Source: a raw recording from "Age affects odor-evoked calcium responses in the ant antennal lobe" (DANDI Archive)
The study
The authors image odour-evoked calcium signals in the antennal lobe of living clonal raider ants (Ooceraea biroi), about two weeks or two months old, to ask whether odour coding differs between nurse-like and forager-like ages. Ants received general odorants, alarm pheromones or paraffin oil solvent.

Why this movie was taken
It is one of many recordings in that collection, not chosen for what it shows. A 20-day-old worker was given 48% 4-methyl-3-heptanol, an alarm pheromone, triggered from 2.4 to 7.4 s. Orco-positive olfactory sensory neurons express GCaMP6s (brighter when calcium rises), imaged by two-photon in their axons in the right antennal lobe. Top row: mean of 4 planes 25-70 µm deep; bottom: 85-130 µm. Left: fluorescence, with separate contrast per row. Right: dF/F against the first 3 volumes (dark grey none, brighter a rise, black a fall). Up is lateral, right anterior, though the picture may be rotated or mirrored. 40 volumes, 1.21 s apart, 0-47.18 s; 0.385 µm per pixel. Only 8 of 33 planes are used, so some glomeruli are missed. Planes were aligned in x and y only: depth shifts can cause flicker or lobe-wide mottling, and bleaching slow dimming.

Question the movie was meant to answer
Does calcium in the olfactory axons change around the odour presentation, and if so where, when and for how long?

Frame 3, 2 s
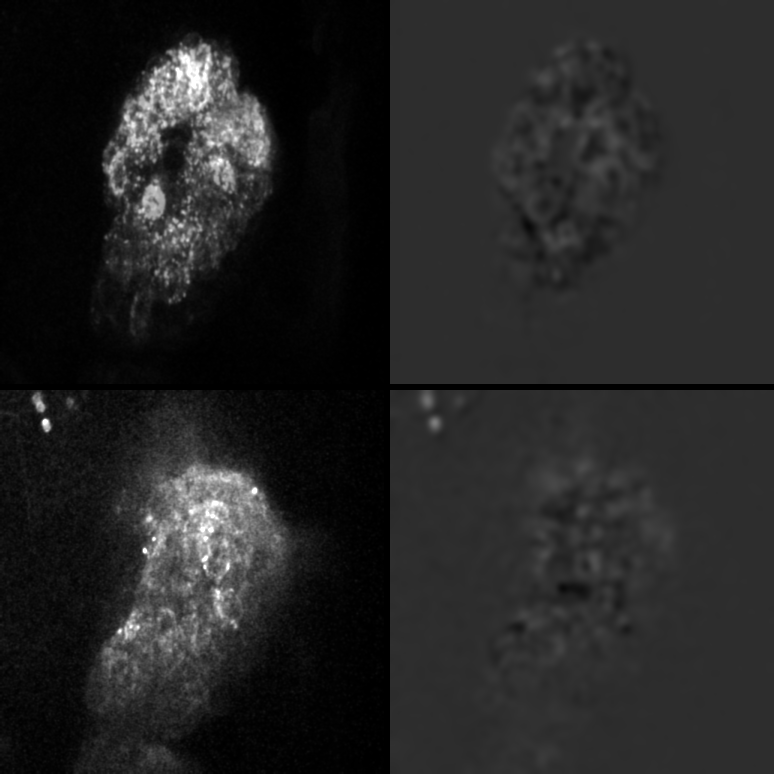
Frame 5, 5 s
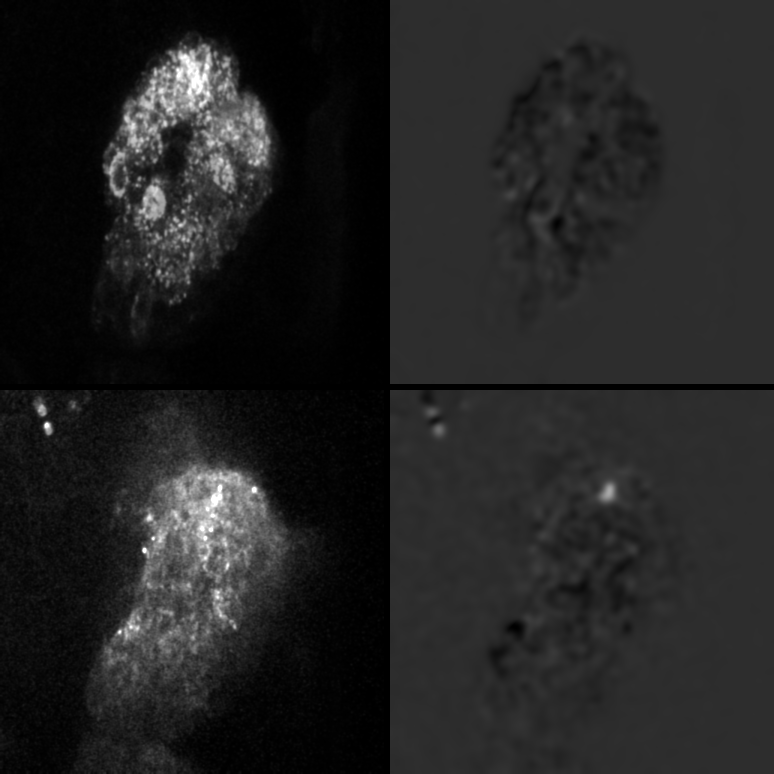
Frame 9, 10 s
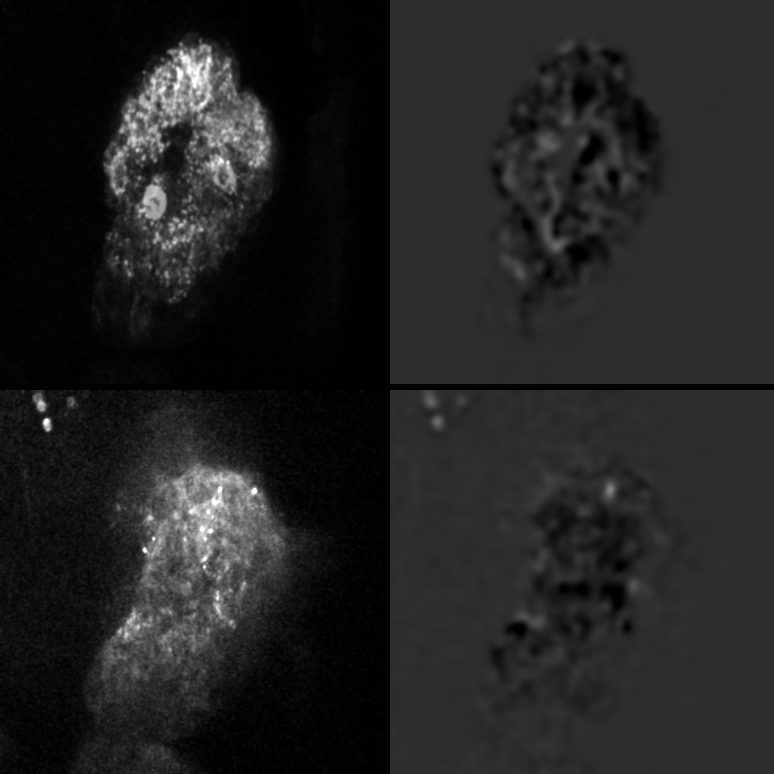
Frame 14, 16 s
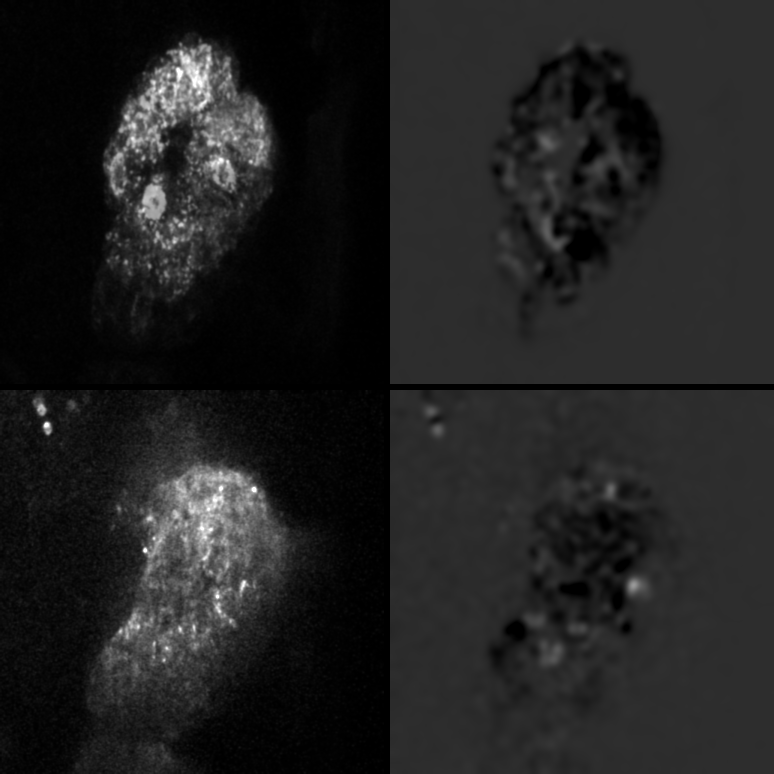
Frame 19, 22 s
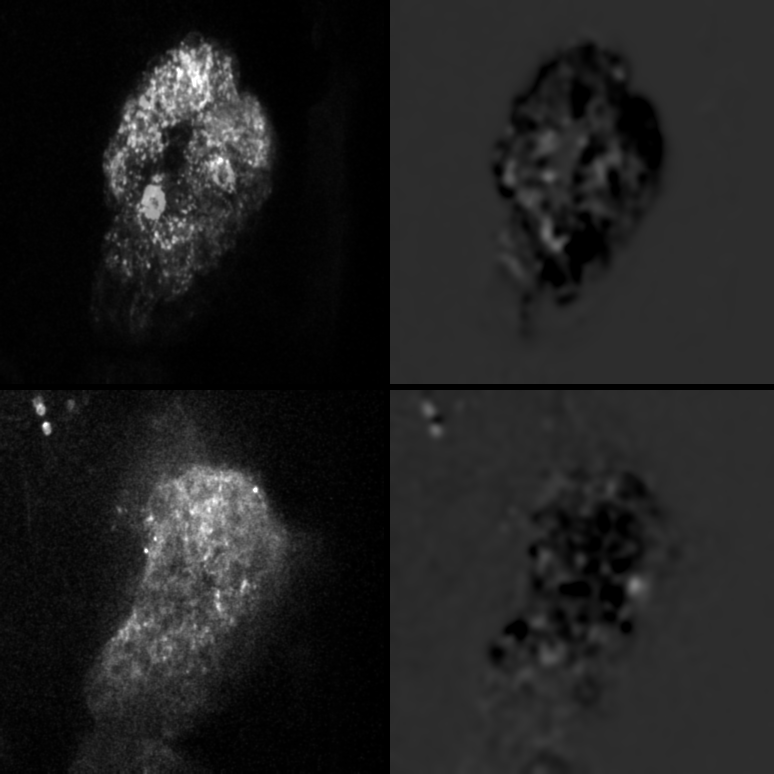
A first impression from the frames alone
Small lateral patch brightens 1-2 s after the alarm-pheromone trigger and fades over about 15 s. Seen: a gain is faint at 3.6 s, clear at 4.8-6 s, and still weakly visible at 16 s. It has no comparable loss beside it, while nearly all other deep axons are flat or darkening. From the notes: raw fluorescence there rises about 70%, the patch is about 6 µm wide, and a second trial gave only about a sixth of this rise. Established: axons sharing a receptor converge on one glomerulus, so a sparse odour response should be compact. Inference: this is the best onset-locked candidate. Its small size may mean that only part of a glomerulus lies in the averaged planes, or that calcium rises in a subset of axons or terminals within it. The slow tail could be lingering vapour, slow calcium clearance or indicator kinetics.

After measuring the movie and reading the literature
Alarm scent probably lights one tiny axon patch
As this ant was given an alarm scent, one patch of smell-nerve endings a few thousandths of a millimetre across brightened within about two seconds and faded over some 20 to 35 seconds, and nearly the same spot brightened about half as much, less securely, in a second trial with the same scent.

Axons of ant smell neurons sharing a receptor are expected to meet in one glomerulus, so a selective odour should light a compact spot. In this 20-day-old worker given 4-methyl-3-heptanol, one such spot appears near the lateral end of the deep lobe. What would prove the cause is missing: no solvent movie, no depth registration of all planes, no matched site in another ant.

The brightening itself is secure in 1 of 1 main movie. Core fluorescence is 353-365 for three volumes, a third higher at 3.6 s and 68% higher at 4.8 s, while the ring gains 5% and the lobe does not gain. The half-maximum area is 12 um2. It passes half height at about 20 s and reaches baseline at about 35-40 s, slower than first described. The same mask elsewhere in the lobe has an sd of 0.078 against 0.88. There is no adjacent loss, and removing six lobe components leaves an amplitude of 0.80.

Whether odour caused it is less secure. Of 9 compact rises in the deep lobe of this movie, only this one reaches half height in frames 3-7 and the other 8 come later, so timing in one trial proves little. The repeat carries the argument. In 1 of 1 second heptanol trial, nearly the same place rises from frame 4 to about half the size. It ranks first among in-lobe sites by the smaller rise, and 0 of 134 displaced comparisons equal it. Against this, the repeat falls from 0.39 to 0.12 +/- 0.06 after six components, has losses beside it, and sits about 4 px away with no registration error to explain that. In 0 of 1 heptanone trials does the site rise above chance. I put an odour-evoked response at about 65%.

Averaging four planes, aligned only in x and y, could shape what is seen. It could make part of a glomerulus look like a tiny unit, dilute the size of the change, or turn a depth shift into a rise; the last is unlikely in trial 1 but open in trial 2. The small size is therefore no evidence that only some axons respond, and the cause of the tail is untested.

The source paper already reports sparse alarm responses at this age, so the event is ordinary in kind; only this patch's details remain. One side point: a second site answers in 2 of 2 heptanol trials only from 8.5-11 s. The early patch overlaps the authors' frames 1-5 baseline, which cuts its measured rise from 0.48 to 0.19 in trial 1. This concerns one ant and two trials.

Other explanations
1. Spontaneous or non-odour-locked terminal activity, about 15%. For: 8 of 9 compact rises reach half height outside the trigger window (some may be late odour responses or drift), including an isolated spot switching on at 25 s. Against: same onset frame and nearly the same place in 2 of 2 heptanol trials; 0 of 134 displaced controls.
2. Depth drift bringing a bright process into the averaged planes, about 13%. For: largest whole-movie frame change is frame 2 to 3; the bright area just below later darkens; the trial-2 rise mostly goes with six lobe components. Against, in trial 1: no paired loss, amplitude kept at 0.80, onset a volume after the jump, smooth decay.
3. Solvent or valve (mechanical) response, about 7%. For: early onset. Against: no clear rise in the heptanone trial, which has the same valve switch; the authors report checking each ant with paraffin oil for a constant baseline, not specifically this site. No solvent movie here.
Slow tail: lingering vapour, slow clearance and GCaMP6s kinetics are not separable. Other sites in this ant also last over 15 s.

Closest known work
Nearest, opened: PMC11265976. Same data set, odour and age; sparse compact glomerular responses to alarm pheromones. It differs in quantifying identified glomeruli across ants. What is left as new is only this single patch's size, onset and repeat.
PMC10334690 (Hart et al. 2023): tried, not in the open collection; known only from its citation as the earlier sparse alarm map.
PMC8270923 (passages opened): different presynaptic patterns within single Xenopus glomeruli. Same idea of partial-glomerulus activity; differs in animal and in fast dense 3D sampling.
PMC5960692 (passages opened): Drosophila receptor axons show on, off and prolonged responses. Same lasting tails and late responses; different animal and odours.
PMC13733831 (abstract only): spontaneous calcium events in O. biroi pupal sensory neurons. Bears on rival 1; different stage.

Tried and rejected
Duplicate frames and saturation: rejected. Movement of the lobe in trial 1: regression leaves 0.80-0.90. My earlier idea that the trial-2 offset is misregistration: rejected, since residual local shift is 0.1 px; the trial-2 peak is really about 4 px away, though only 2 px from the main movie's frame-4 peak at (105,220). My earlier 'ambiguous' for heptanone: a rise that high within 6 px occurs at 22% of lobe places and the regression amplitude is -0.04 to 0.03 with 3-6 components, so no evidence of a response. Exponential fit not identifiable (tau 48 s with a negative floor), not used. Window percentiles in a check (93-98%) are lower because windows contain other events. Automatic lists in rec_16045120 and rec_16046737 are dominated by motion, not used.

